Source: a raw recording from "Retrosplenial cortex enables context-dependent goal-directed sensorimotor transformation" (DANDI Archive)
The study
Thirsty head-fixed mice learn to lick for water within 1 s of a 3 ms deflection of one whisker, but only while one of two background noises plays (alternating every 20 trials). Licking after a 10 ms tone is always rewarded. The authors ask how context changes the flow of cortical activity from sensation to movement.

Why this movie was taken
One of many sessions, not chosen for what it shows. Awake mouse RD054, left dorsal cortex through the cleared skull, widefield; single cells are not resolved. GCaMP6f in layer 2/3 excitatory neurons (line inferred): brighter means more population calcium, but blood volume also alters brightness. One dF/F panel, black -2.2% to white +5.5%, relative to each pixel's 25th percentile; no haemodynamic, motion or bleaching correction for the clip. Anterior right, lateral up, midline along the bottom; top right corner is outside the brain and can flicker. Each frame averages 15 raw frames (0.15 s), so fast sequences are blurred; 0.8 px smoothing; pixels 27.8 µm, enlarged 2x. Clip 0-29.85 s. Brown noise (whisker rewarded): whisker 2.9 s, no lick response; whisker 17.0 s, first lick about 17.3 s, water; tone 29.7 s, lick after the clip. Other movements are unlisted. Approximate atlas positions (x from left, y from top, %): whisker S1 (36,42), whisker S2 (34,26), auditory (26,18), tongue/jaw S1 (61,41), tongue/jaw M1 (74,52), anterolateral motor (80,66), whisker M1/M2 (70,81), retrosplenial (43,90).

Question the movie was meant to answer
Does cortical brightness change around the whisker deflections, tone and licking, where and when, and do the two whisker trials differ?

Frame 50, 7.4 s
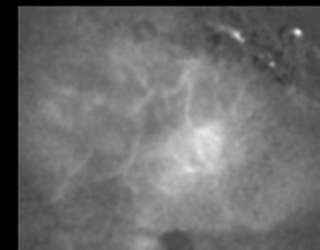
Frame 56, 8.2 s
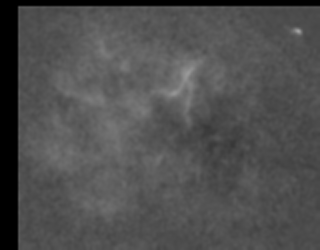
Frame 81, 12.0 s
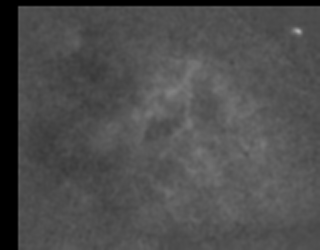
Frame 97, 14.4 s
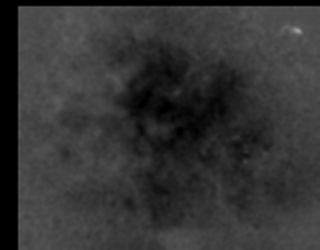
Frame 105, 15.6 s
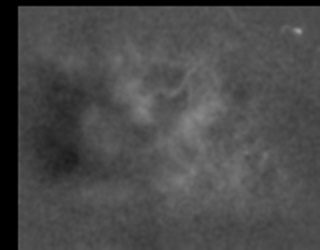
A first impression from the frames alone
Strong bursts before the lick are not followed by dark arteries; later bursts are, as if neurovascular coupling changes state. Seen: the 7.4 s burst (about 4.5%) and the 13.4-13.7 s burst (3-4%) are followed about 0.7-1 s later by diffuse dips (8.4, 14.4 s). The artery branches do not stand out dark in those dips, and at 8.2-8.4 s they are brighter than the tissue. After the bursts at 17.4, 20.7 and 24.3-24.6 s the same tree turns sharply dark (19.2-19.6, 21.8-22.1, 25.9-26.4 s). The 7.4 and 17.4 s bursts have similar peaks, so peak local calcium alone does not predict the arterial response. Established: arterial diameter depends on arousal and neuromodulators as well as local firing. Inference: licking, water or lasting arousal may change arterial responsiveness, or post-lick bursts may last longer and add up. The percentile baseline cannot by itself create a new dark tree, but it does affect the early bright contrast.

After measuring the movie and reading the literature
Arteries also darken, less, before the lick
In this recording the surface arteries did darken after both strong bursts of brightness before the rewarded lick, only less than after the longer and larger bursts that followed it, so the recording does not show that the blood vessels changed how they respond.

The test that would settle the proposed mechanism, separating reward from licking, movement and activity over a whole session, could not be run. What can be checked is whether arteries really failed to respond before the lick. They did not fail.

On the supplied display the tree is black after the later bursts, and its trunk is bright at 8.2-8.4 s. That display compares each moment with one low percentile of the clip, and the arteries were already brighter than that reference before the early bursts. Measured with artery maps from another session of the same mouse, against the moments just before, 2 of 2 early bursts darken the tree (0.28 and 0.33 units; null about 0.07). The 17 and 24 s bursts give 0.84 and 0.43. At 20.8 s there is no further darkening relative to the frames just before, because the tree was still dark (0.01; 0.71 from the earlier rest level). Averaging 15 frames and smoothing cannot create these branches, but the percentile reference does hide the early ones, and clipping understates the late ones.

The bursts also differ: later ones have two to four times the brightness-time area and more movement at the field edge. Darkening per area is not raised after the lick, and a response kernel fitted only after the lick underpredicts both early bursts. Within this clip, a rise in responsiveness is therefore unnecessary.

Several measurements go the other way. Per local peak, the 17 s response exceeds the early ones (0.30 against 0.13 and 0.18). Five events give no significant correlation with area or peak, and in the other session low unlicked bursts barely darkened arteries although their area exceeded that of the lick burst. One kernel fitted to all frames describes the pre-lick period badly (R2 -0.14). In another mouse, 791, an unlicked burst with a higher peak than the licked one gave a quarter of the darkening, with equal edge movement, although the template favoured the licked event. Against a need for reward, 840 shows strong darkening with no listed lick or water, also with a self-derived template. In GFP mouse 423, with no calcium signal, arteries darkened most after the lick.

I conclude that arterial responses grade with large, licking- or movement-associated events, and that their cause is not resolved here. The nearest paper opened, PMC8802326, already describes movement-driven vascular signals that grow with event duration; PMC12119086 shows vessel area modulating GFP brightness. The source passages read do not discuss vessels. What remains is a caution about percentile baselines and one untested possibility.

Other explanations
1. Responsiveness rises with licking/water (about 10%). For: 791 and 782 contrasts above; 17 s event high per peak. Against: in this clip late rise per area is not higher and the 24 s event is lowest; both early bursts exceed the post-lick kernel; 840 shows a large response with no listed lick (provisional).
2. Separate movement, licking or arousal drive adding to local activity, without a gain change (about 15% as the sole cause; otherwise part of the best explanation). For: lick events dominate 3 of 3 clips including GFP, where calcium is irrelevant. Against: corner movement does not separate the two 791 events. No pupil, jaw or body trace here.
3. Baseline or display alone (about 3%). Explains why the early response looks absent; cannot explain 0.28-0.33 against 0.84 and 0.43 with local references.
4. Motion or focus edges (about 2%). Branched dark lines last 1-2 s and persist after the corner settles at 21.6-22 s; but edge shading affects frames 136-140 and the 20.8 s reference.

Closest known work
Nearest opened: PMC8802326 (passages): body and facial movements, even brief twitches, drive neural and blood-volume signals in awake mice; responses are repeatable for events of comparable duration and grow with duration (mainly veins; arterial dilation plateaus within a few seconds). Same: event-linked, duration-graded vascular signals. Differs: no before/after-lick comparison in the passages read.
PMC12119086 (passages): GFP brightness varies inversely with vessel area and has a complex relation to behaviour. Same optical mechanism; differs in areas and task.
PMC7556878 (passages): locomotion dilates arteries; blood volume grows with bout length; similar neural activity can accompany very different arterial diameters.
PMC4922613 (passages): global haemodynamic component follows pupil.
PMC6493772 (abstract only): reward and engagement modulate haemodynamics in monkey V1.
Left as new: nothing established; only the untested possibility of a rapid lick- or reward-linked gain.

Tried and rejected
A post-lick-derived mask with flanks gave similar drops before and after (0.9-1.0 against 0.7-1.25) but is circular. A consensus mask using the 20.1-20.4 s reference failed, since the tree was already dark. Fine-structure skewness was insensitive to the obvious tree. The pre-lick-only kernel was degenerate. My earlier statements that all five bursts darken the tree and that area accounts for size are withdrawn: 4 of 5 with a local reference, and area fails in 782 and 791.

